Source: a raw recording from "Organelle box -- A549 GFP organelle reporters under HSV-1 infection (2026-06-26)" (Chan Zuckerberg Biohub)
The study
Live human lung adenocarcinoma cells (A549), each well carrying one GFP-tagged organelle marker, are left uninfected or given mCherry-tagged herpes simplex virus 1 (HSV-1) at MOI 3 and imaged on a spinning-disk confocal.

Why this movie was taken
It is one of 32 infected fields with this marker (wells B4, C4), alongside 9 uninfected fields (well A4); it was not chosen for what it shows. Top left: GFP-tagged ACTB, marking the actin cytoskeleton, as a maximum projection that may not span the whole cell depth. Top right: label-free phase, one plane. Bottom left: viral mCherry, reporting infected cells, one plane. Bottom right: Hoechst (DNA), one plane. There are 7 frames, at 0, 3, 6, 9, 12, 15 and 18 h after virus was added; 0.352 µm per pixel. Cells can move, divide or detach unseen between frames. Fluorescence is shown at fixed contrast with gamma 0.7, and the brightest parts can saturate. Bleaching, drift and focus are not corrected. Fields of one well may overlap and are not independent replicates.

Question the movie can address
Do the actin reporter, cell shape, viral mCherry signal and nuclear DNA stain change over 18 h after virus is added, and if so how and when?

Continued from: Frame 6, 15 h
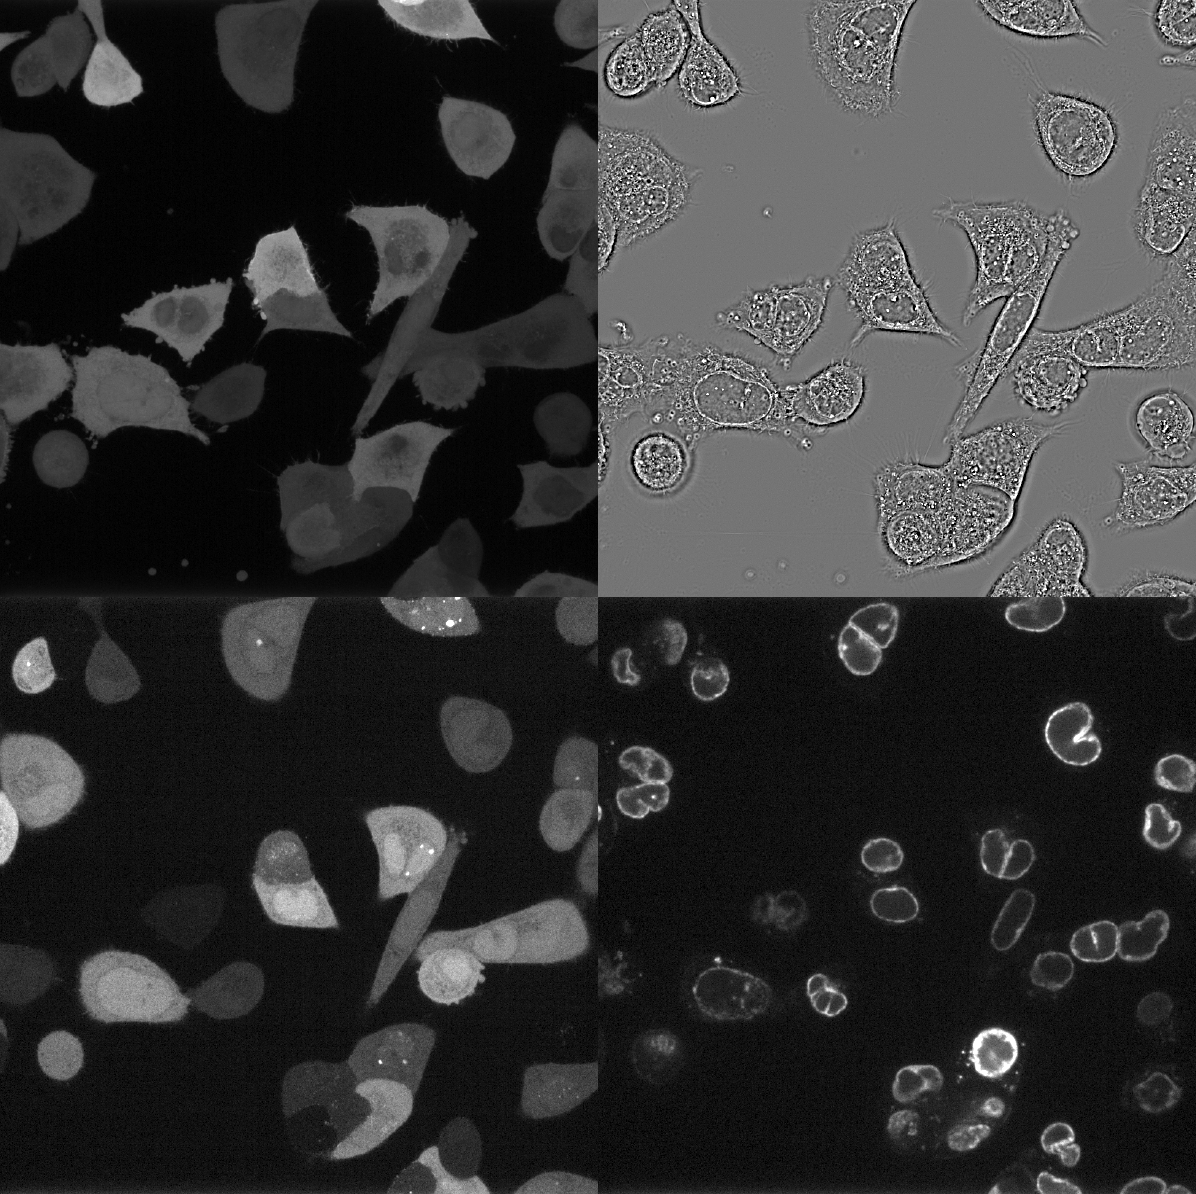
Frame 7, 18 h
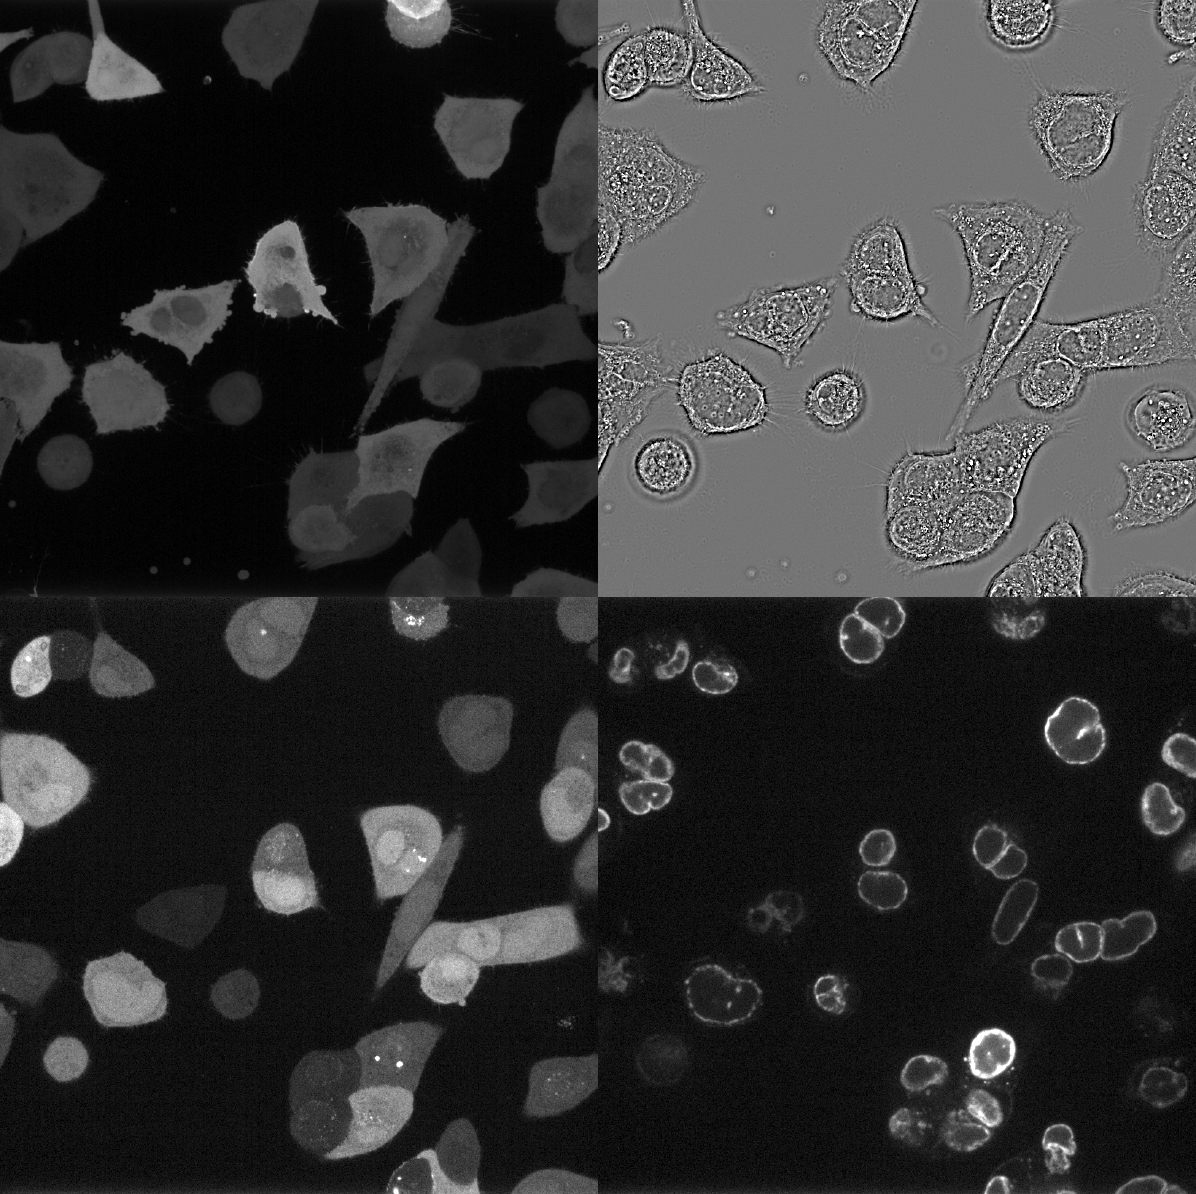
By 18 h nearly every cell carries viral reporter, yet actin still shapes protrusion and retraction, and no general detachment or cytoskeletal collapse is visible. The large infected cell retracts its trailing end into a compact, spiked polygon and loses contact with its neighbour, which becomes a sphere ringed by fine probable retraction fibres. Its nucleus still matches the cytoplasm in GFP-ACTB, so the loss of nuclear exclusion seen at 15 h persists. A punctate cell at the top edge also rounds. Meanwhile the tailed, actin-bright cell that began to spread from a ball at 15 h flattens into a triangle as its mCherry rises, and the notched-nucleus cell, the 12 h teardrop, gains broad corners. The blebbed cell's edge has smoothed, probably as cortex rebuilt beneath its membrane, so blebbing was not terminal.

Viral protein remains concentrated in many nuclei. Two puncta brighten within the strongly Hoechst-stained nucleus in the lower cluster, fitting nuclear assemblies, while Hoechst rims persist elsewhere.

In the central pair, strong GFP-ACTB now surrounds the dimmer cell's nucleus, but the single-plane mCherry boundary remains. Overlap in the actin projection is likelier than full fusion.

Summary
These A549 cells use cortical actin, protrusions and adhesions to balance spreading against contraction. HSV-1 is known to express its genes and replicate in the nucleus, displacing host chromatin. At 0 h most cells were flat, in connected islands, without mCherry. By 6 h many had lost contacts and become spindles or spheres, most of them after 3 h and often before detectable reporter, while uninfected fields kept spreading. Faint mCherry appeared in one cell at 3 h, in several by 6 h, in about a dozen by 9 h and in nearly all by 18 h. Hoechst rims around dark interiors appeared first in single cells at 3 to 6 h and became widespread from 9 h, consistent with replication compartments. Between 6 and 12 h several neighbours merged into binucleate or multinucleate cells, one with clear mixing of GFP-ACTB. From 12 to 18 h, mCherry became concentrated in many nuclei, with puncta in some, and at 15 h one large cell lost nuclear exclusion of GFP-ACTB. Actin-driven remodelling continued: several rounded cells spread again while their mCherry rose, one blebbed cell smoothed its edge, and others rounded late. No general actin collapse or detachment was seen.

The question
This movie answers the question largely. Viral expression rises clearly: absent at 0 h, faint at 3 h, common by 9 h and nearly universal by 18 h. Shape changes most between 3 and 6 h, when GFP-covered area falls by nearly 40%; total area then stays nearly level while single cells re-spread or round. In two uninfected fields area rises throughout. GFP-ACTB shifts from sheets toward cortex and spikes by 6 h, following shape, but the projection misses thin margins at 0 h, and with unequal expression filament loss cannot be measured. Hoechst moves from filled nuclei at 0 h to widespread rims at 15 and 18 h; uninfected nuclei stay filled, so the rims belong to the infected wells, although a few precede detectable reporter. Handling and imaging alone are therefore unlikely causes, but without an inactivated-virus control, entry and other inoculum effects cannot be separated from viral gene expression.

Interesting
1. Rounding precedes reporter, and several cells re-spread from 9 to 18 h despite rising mCherry. Uninfected fields show no such wave, so contraction may be a transient response to entry or early infection. The sequence is clear, its mechanism is not. Compare UV-inactivated virus, and inhibit ROCK.

2. Neighbours merge selectively. Above the long thin cell, a GFP-bright ball and a dim cell at 6 h become one binucleate cell at 9 h with even, intermediate GFP and even mCherry, which supports fusion with high confidence. The former spindle cell and left-edge sheet are probable fusions; the rejoined daughters could be incomplete division. The central pair keeps a sharp mCherry boundary throughout. Mix cells carrying different cytoplasmic labels, add a membrane marker, image faster and block glycoprotein-driven fusion.

3. In the large actin-expressing cell, the nucleus is darker than cytoplasm in GFP-ACTB from 0 to 12 h, then matches it at 15 and 18 h. Nuclear signal rises as cytoplasmic signal falls, before the cell compacts, so a real redistribution is likely (moderate confidence). Two flat cells in another infected field of this well make the same abrupt change, one between 9 and 12 h and one between 12 and 15 h, and uninfected nuclei do not. A leaky nuclear envelope, reported late in HSV-1 infection (PMC6584977), or altered actin transport could explain it. Use confocal stacks, a nuclear-actin probe, untagged GFP and an inert size marker, with and without virus.

